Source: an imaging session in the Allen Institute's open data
# Somatostatin cells that favour motion against the flow

Somatostatin (Sst) interneurons are usually described as the visual cortex's averagers. They pool the activity of many excitatory neighbours, respond best to large uniform patterns, and return inhibition that damps whatever is the same everywhere. In this mouse most did respond to large gratings, but moving dots revealed something more specific. Sst cells in primary visual cortex (V1) nearly ignored a screen full of dots moving together. They responded, a few very strongly, when a small patch of dots moved against the background, but only if the background flowed in one particular direction. The mirror image of that stimulus did almost nothing.

Meanwhile, Sst cells in higher visual areas burst together when the mouse flicked its eyes, even in front of a black screen. These are observations from one session in one animal, and the explanations offered for them are untested.

## The cells and the experiment

Sst cells inhibit the dendrites of excitatory pyramidal neurons, where those neurons receive much of their information about context. They are themselves inhibited by a second class of interneuron, the VIP cells. Other work has shown that Sst cells are driven largely by local pyramidal cells and help suppress responses to large stimuli (Adesnik and colleagues, 2012).

The mouse was a four-month-old male whose Sst cells made the calcium indicator GCaMP6f. It was head-fixed, free to run on a disc, and had no task. It ran for a quarter of the 69 minutes. A two-photon microscope followed 156 distinct cells: 26 in V1, 43 in the anterolateral area (AL), 54 in the anteromedial area (AM) and 33 in the rostrolateral area (RL). Each area had an upper plane, 150–175 µm deep, and a deep plane at about 265–290 µm.

The mouse first saw small gratings that mapped receptive fields, then full-screen gratings, two minutes of grey and two minutes of black. Then came 2,024 one-second presentations of bright moving dots on a dark screen, half a second apart. The dots filled a small central patch, or the whole screen, or both with different directions. Here "backward" means from nose toward tail, the way the world streams past an advancing mouse. That naming assumes the rig's usual convention for directions.

The V1 cells looked almost straight at the patch: the receptive fields that could be mapped lay a median 10° from the screen's centre. Those in the higher areas lay 30–40° away and mostly saw the background. Differences between areas are therefore also differences in viewpoint.

Responses below are percentage rises in fluorescence. Cells called reliable passed a statistical test that allowed for the number of cells examined.

## 1. Most Sst cells are quiet, and uniform dots barely move them

While the mouse sat still before the grey screen, 145 of the 156 cells produced no large calcium transient in 78 seconds. Large here means four times the recording noise, typically a 40% rise, so sparse spiking would be missed. Across the session, such transients typically lasted 0.7 s at half height.

Full-screen gratings recruited 130 cells, and the median cell rose by 9%. A uniform field of dots raised it by only about 1%. During the 50 minutes of dots, the median cell gave one large transient every two minutes, and just 16 cells supplied half of all transients.

Order in the motion made the dots less effective, chiefly while the mouse ran. In the higher areas, running responses averaged 13% for fully incoherent dots (12 trials), 3% when 60% of the dots moved together, and 1% when all did. AL and AM supplied nearly all of this effect. At rest, all three gave 2–3%. Over all areas and trials, 32 cells reliably preferred incoherent motion and five preferred coherent motion.

A likely reason is that an Sst cell reports how many of its neighbours are active. Scattered directions should recruit pyramidal cells of every direction preference, whereas one direction recruits only a subset. The advantage of gratings is harder to interpret, because they came earlier and on a brighter screen.

## 2. V1 cells single out one kind of relative motion

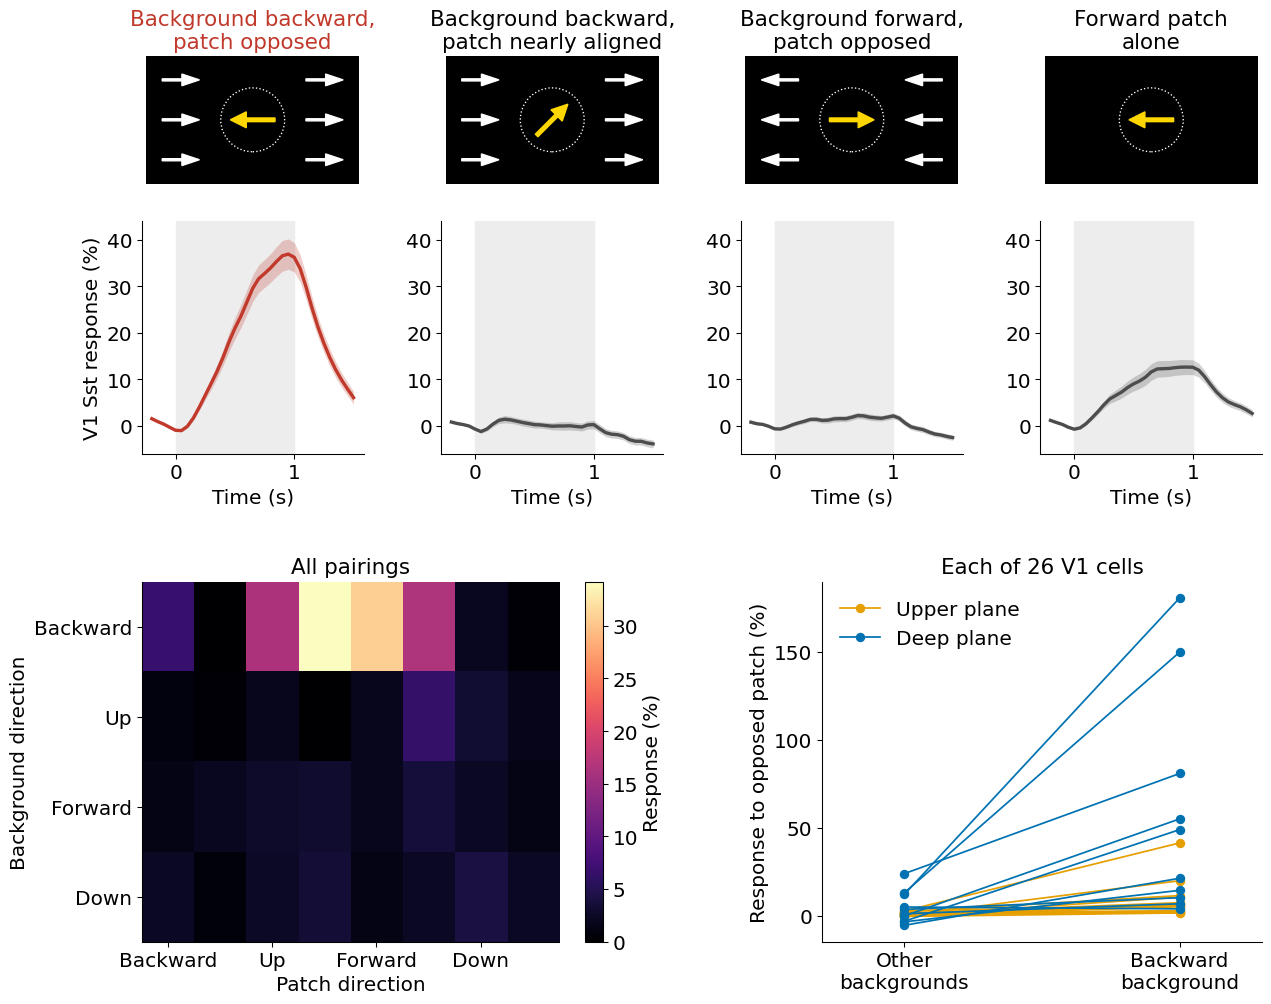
The upper panels show the average V1 response to four arrangements of dots; the sketches are not to scale. Below are the individual cells and all pairings of patch and background, with the uniform field standing in for matching directions.

When the background flowed backward and the patch moved within 45° of the opposite way, V1 Sst cells rose by 27% on average (66 trials). On that background an upward patch also worked (16%), but a downward one did not (2%). Turning the patch to run nearly with the background abolished the response (0.1%). Opposition in itself was not enough. An opposed patch on a forward background gave 1.6%, on an upward background 3.7%, and on a downward background 2.2%. The patch alone gave 10%, and the backward field alone 7%.

The cells largely agreed. Twenty-five of 26 responded more to an opposed patch on the backward background than on the other three, and 17 did so reliably. Twelve remained reliable after full subtraction of the glow from surrounding fibres. The same four pairings, all with a backward background, ranked highest among 28 in both halves of the session.

Strength was very uneven. Deep cells averaged 57% and the much dimmer upper cells 8%. The median cell gave 7%, no more than it gave to gratings. Three deep cells, within about 130 µm of each other, rose by 180%, 150% and 81%, well beyond the sum of their responses to the parts. The strongest gave only 3% to the same patch alone. The remaining cells still preferred the backward background, 13% against 0.7%, but they gave 10% to the patch alone. Much of their preference was therefore suppression by the other backgrounds.

The mouse's own reactions do not account for the preference. Its eye drifted with the background and its pupil constricted, but both did so about equally whether the patch was opposed or nearly aligned. The screen's overall brightness was also the same. None of the 130 cells in the higher areas reliably preferred the opposed patch to the nearly aligned one, which argues against a general jolt of arousal.

Sensitivity to opposed motion is known in the mouse superior colliculus, where superficial excitatory cells are boosted by an opposite surround while inhibitory cells are suppressed by any surround (Barchini and colleagues, 2018). Here it appears in cortical inhibitory cells, and it is tied to one background direction.

The probable source is a local group of pyramidal cells that prefers this conjunction, which the Sst cells then pool. Why backward flow? VIP cells and upper-layer pyramidal cells in V1 are known to favour that direction at low contrast (Millman and colleagues, 2020), so the circuit already treats it specially. One guess is that V1 is built to notice objects that move against the flow made by walking. But only one small piece of V1 was seen, and a neighbouring piece might favour another pairing.

## 3. That response needs clean motion and fades at rest

The response to the effective pairing separated from the others about 0.2 s after the dots appeared. It reached half its height at 0.5 s and peaked only as the stimulus was ending. Responses to gratings and the lone patch were nearly as slow, reaching half height at 0.4 s. Excitatory synapses onto Sst cells are known to strengthen during a train of spikes, which would suit such climbs, though the indicator adds its own delay.

Lowering coherence from 100% to 60% cut the response from 27% to 11%, while responses to the other opposed pairings stayed small, at 3.6%.

It also faded with time. With the mouse still, it averaged 56%, 26%, 25% and 14% in successive quarters of the dot period, although each quarter held only 6 to 16 such trials. The cells were not simply losing their signal: their response to the lone patch during running stayed at 23–24% in all four quarters. The fading was not evident in the few running trials with the effective pairing. It could be habituation in the cells that supply the signal, or a slow change in the resting animal's alertness.

## 4. Running boosts the V1 response to the lone patch

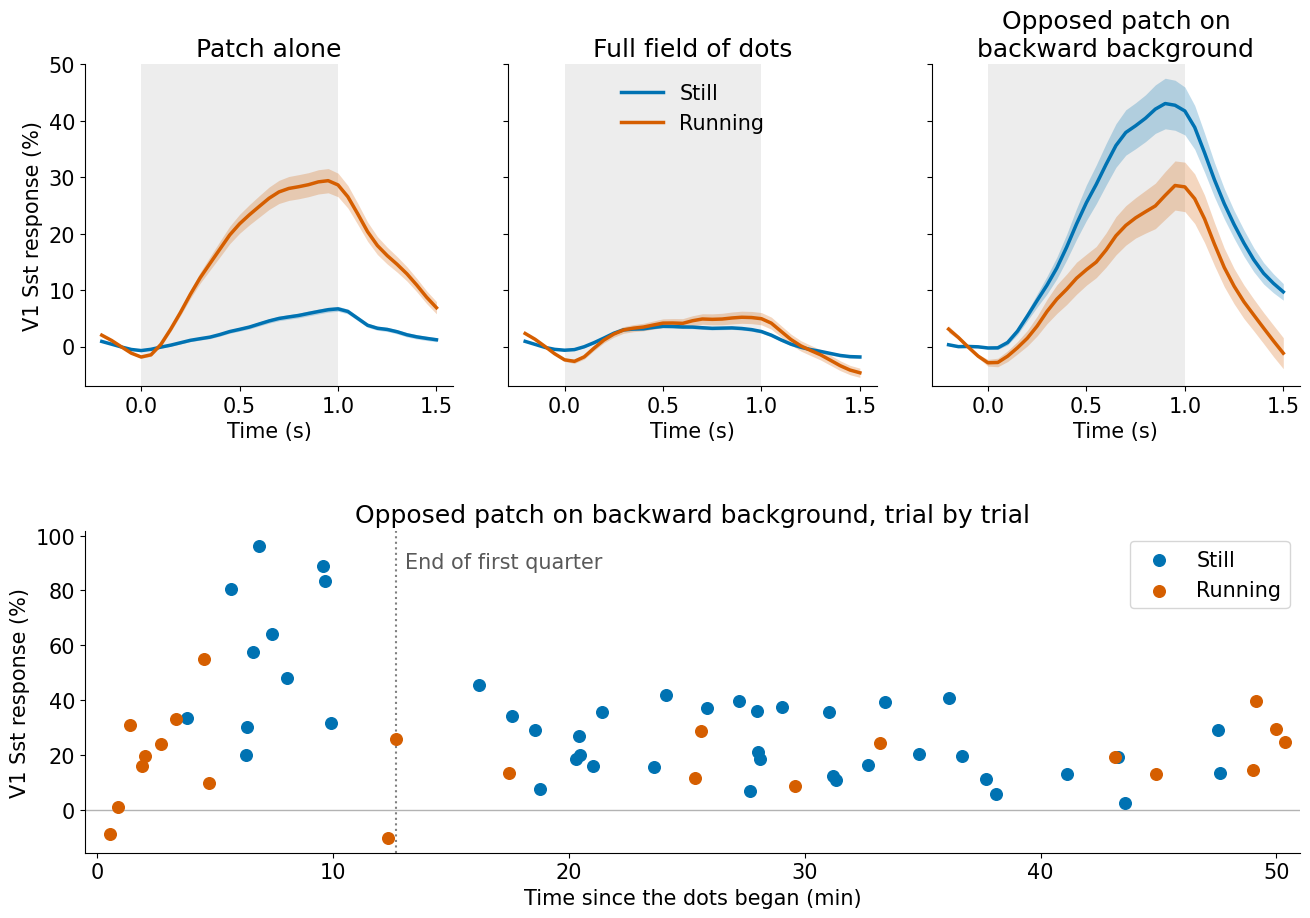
Running did not turn all responses up together. It raised the V1 response to the lone patch fivefold, from 4.5% to 24%, with reliable increases in 17 of 26 cells and decreases in none. The response to a full field moved only from 2.9% to 4.4%.

The opposed patch on a backward background gained nothing, averaging 31% at rest and 19% in 22 running trials. As the lower panel shows, that gap arose in the first quarter, when resting responses were at their height and the running mouse's gaze was often displaced. Afterwards the two states were alike, at 24% and 21%. This counts against the simplest version of the walking idea above, which would predict the strongest response to opposed motion while the mouse moves.

Individual cells changed in different ways. At rest, one deep cell ignored the lone patch and rose by 197% for the opposed pairing. During running it rose by 127% for the lone patch and 55% for the pairing. In another, running raised the response to the pairing from 22% to 98%.

The boost for the lone patch held on trials without saccades, the rapid eye movements, and was smaller but still clear with gaze matched (16% against 4%). Running in front of the grey screen raised V1 activity by only one or two percentage points. This agrees with reports that locomotion's effect on Sst cells depends on visual input (Pakan and colleagues, 2016).

These cells were also suppressed by a uniform surround, mainly during running. Sixteen V1 cells reliably preferred the lone patch to the full field, and two the reverse. In the higher areas, which mostly looked past the patch, 60 cells preferred the full field and 12 the patch. Dipoppa and colleagues (2018) likewise found size tuning in Sst cells when a stimulus was well centred on them, although in their mice running boosted responses to large gratings. One caution is that the lone patch left the screen darker and the pupil wider.

Probably the Sst cells inherit both effects. Running would amplify the pyramidal cells driven by the patch, and a uniform surround would quiet those same cells. If so, the inhibition that produces the suppression must come from elsewhere, perhaps from Sst cells that look at the surround.

## 5. Higher-area cells burst after saccades, even on a black screen

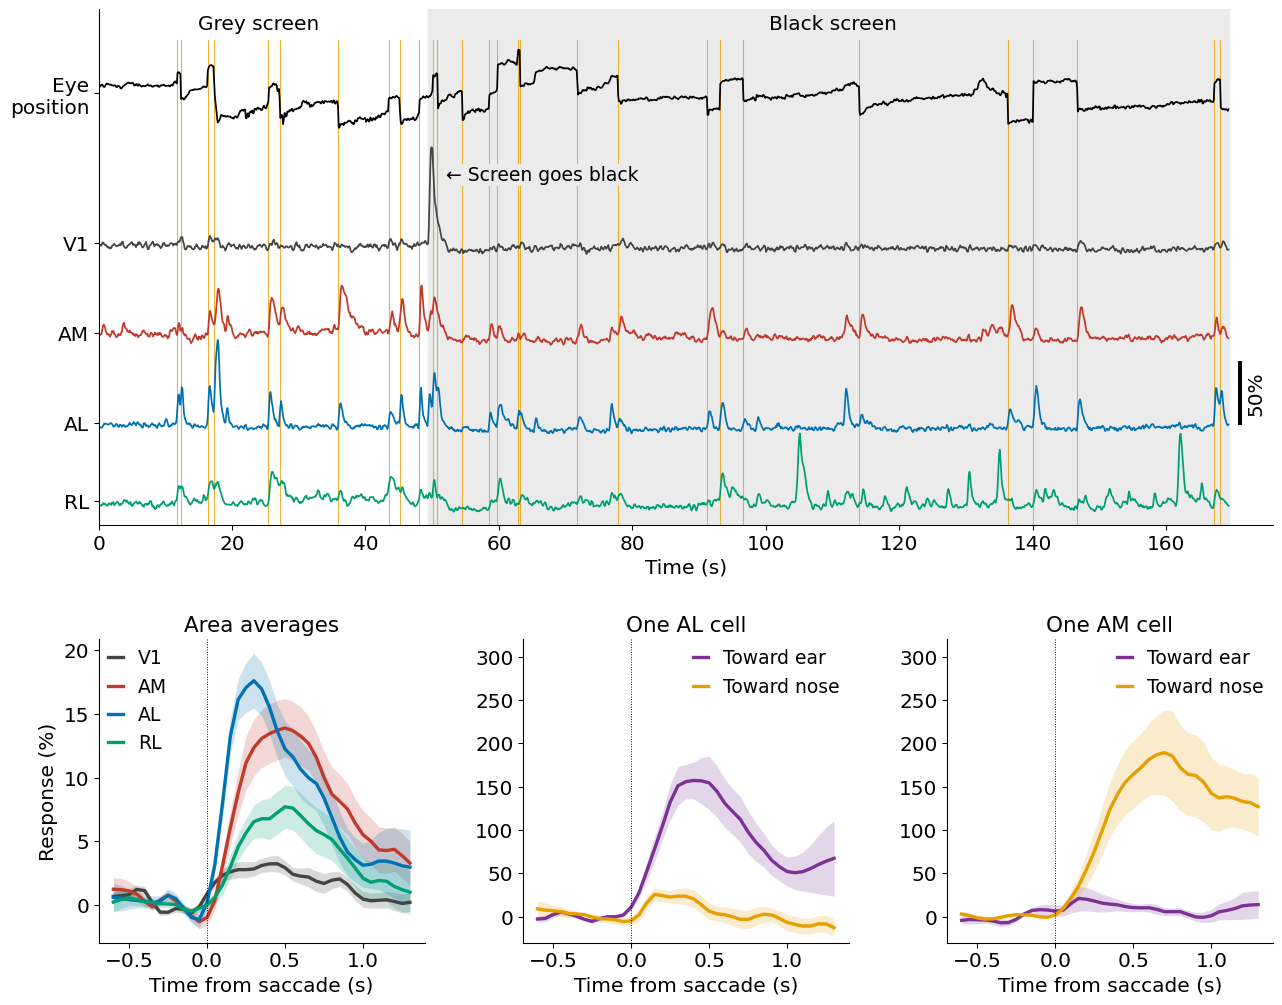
The top panel shows eye position, tracked from a reflection on the cornea, and each area's average activity during the blank screens. Vertical lines mark saccades. The mouse made about 12 a minute while running and one or fewer at rest. It ran through the end of the grey period and nearly all of the black one, making 25 well-measured saccades with no pattern on the screen.

After these saccades, AL cells rose by 14% on average, AM cells by 12%, RL cells by 6% and V1 cells by 3%. Reliable responses appeared in 28 of 43 AL cells, 45 of 54 AM cells, 18 of 33 RL cells and 9 of 26 V1 cells. About two-thirds as many remained after full subtraction of the surrounding glow. AL peaked 0.3 s after the saccade, and AM at 0.5 s. In both areas a saccade was several times as effective as coherent dots during running, and nearly as effective as incoherent ones.

Saccades accounted for most of what looked like spontaneous population activity. Eighteen of 20 bursts in AL and 17 of 22 in AM came within a second after one, where chance would give about 15%. RL was different: 12 of its 20 bursts had no saccade before them, and their cause is unknown.

The responses persisted on the black screen, at 12% in AL and 9% in AM. Brief slowdowns in running without a saccade produced less than 2%. Shaking of the brain is an unlikely cause, because the signals rose and decayed like calcium transients and no cell reliably dimmed. V1 was capable of responding at the time: at the single moment when grey turned to black, its cells jumped by 74%, against 21% in AL, 12% in AM and 1% in RL.

Mouse V1 is known to receive a non-visual saccade signal from the pulvinar nucleus of the thalamus (Miura and Scanziani, 2022). A similar input could recruit Sst cells in higher areas and inhibit dendrites just after the gaze shifts. However, the bursts followed the movement, and a black monitor is not total darkness. The higher-area cells looked nearer the screen's edges, which a saccade could sweep across their receptive fields, so a visual cause remains possible. The bursts also depended on context. Amid the moving dots, saccade responses shrank to about 2% in AL and AM, and about 1% in RL and V1.

## 6. The bursts carry the direction of the eye movement

On blank screens, RL cells rose by 11% after saccades toward the ear and 3% after saccades toward the nose, with nine isolated saccades each way. These directions are inferred from the eye's drift with the dots. AL leaned the same way, 21% against 11%. AM was balanced overall, but held cells of opposite preference. The figure shows two extreme cases. The AM cell rose by 126% for noseward saccades and 14% for earward ones. The AL cell did the reverse, 15% against 135%.

A separate set of 123 saccades during the dots supported this. Thirty-five cells reliably distinguished the two directions, and 30 of them leaned the same way on blank screens. All 11 such cells in RL preferred earward saccades, whereas AM split seven to five.

Earward saccades were the smaller ones, so the size of the movement does not explain their advantage. They did tend to coincide with a check in the mouse's stride, so they may be part of a larger orienting movement. Either way, a uniform arousal signal could not produce opposite preferences in different cells. Individual Sst cells probably sample different pools of direction-specific input.

## 7. One AM cell erupts when the wide-field dots stay away

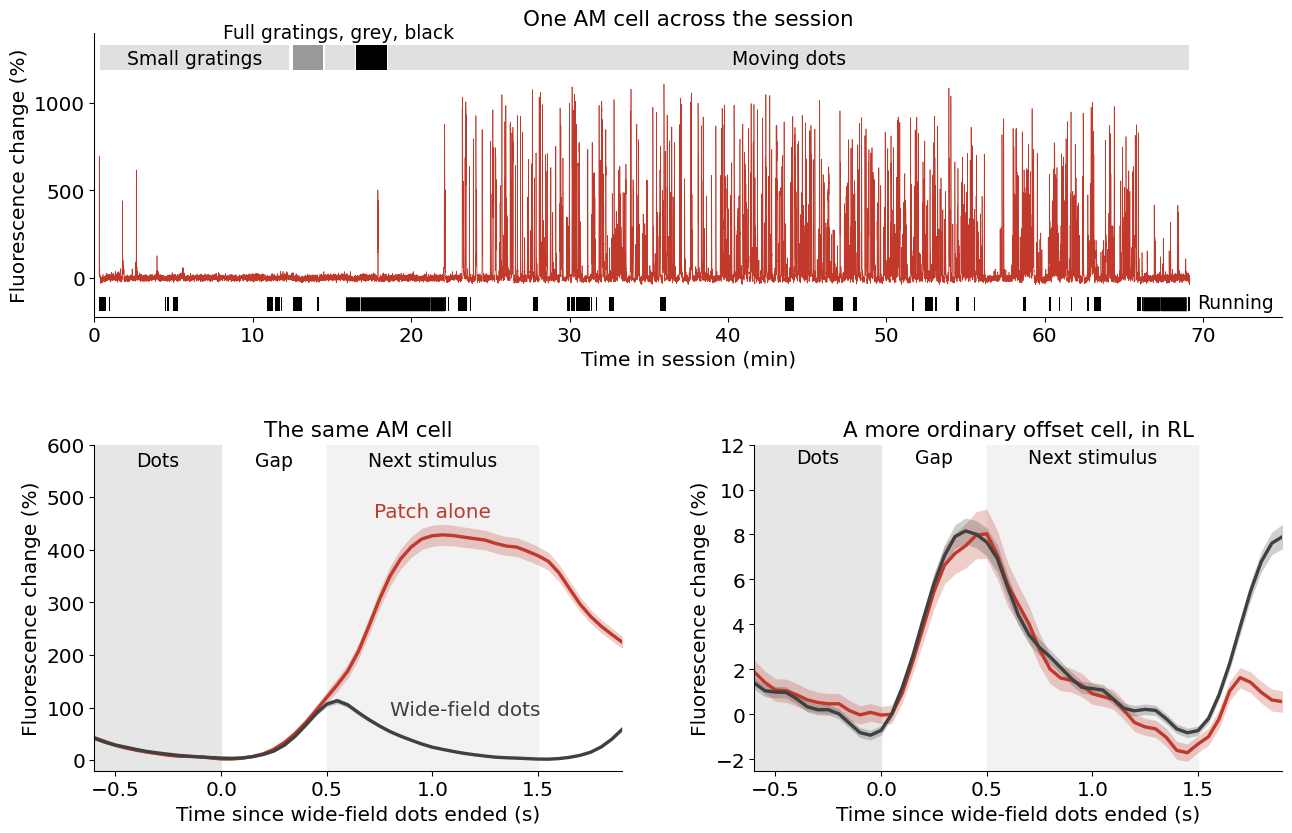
Nine cells, all outside V1, clearly brightened when wide-field dots ended. The RL cell at lower right shows the ordinary form: a small rise in the gap, which fades whatever comes next.

One upper-plane AM cell was extraordinary. It gave six transients above 200% in the first 22 minutes and 567 afterwards, with a median height of about 600%. About 0.2 s after wide-field dots vanished, it began to climb. If they returned on schedule, the climb was cut off near 110%. If only the small patch appeared, the cell continued to an average of about 430%, a second after the wide field had ended. The direction of the patch made no difference.

This resembles a signal for an omitted stimulus, but it needs no expectation, since the climb began before the next stimulus was due. The simpler reading is that wide-field dots, or just their light, hold the cell down and it rebounds on release, perhaps with added drive from the patch. It ignored the gratings and the switch from grey to black, but both came while it was largely silent anyway.

Through the middle of the dot period, the cell responded on 83% of 281 opportunities, including during short runs. During the two prolonged runs that opened and closed that period, it responded on only 3 of 48. The animal's state may gate it, although gaze was also displaced during those runs. It may belong to a rare Sst subtype, or be one of the other neurons that this mouse line is known to label.

## What this suggests about the circuit

In this animal, gratings recruited Sst cells broadly. Otherwise, strong activity was sparse and arrived at particular moments: a patch moving against backward flow, a lone patch or incoherent motion during running, a shift of gaze, the end of wide-field motion. That is compatible with Sst cells pooling their neighbours, provided the neighbours are themselves strongly biased toward those events. No pyramidal cells were recorded, so neither that bias nor the effect of the inhibition was seen directly. The most informative next observation would be whether V1 in other mice, and at other places in the visual field, singles out the same backward flow.

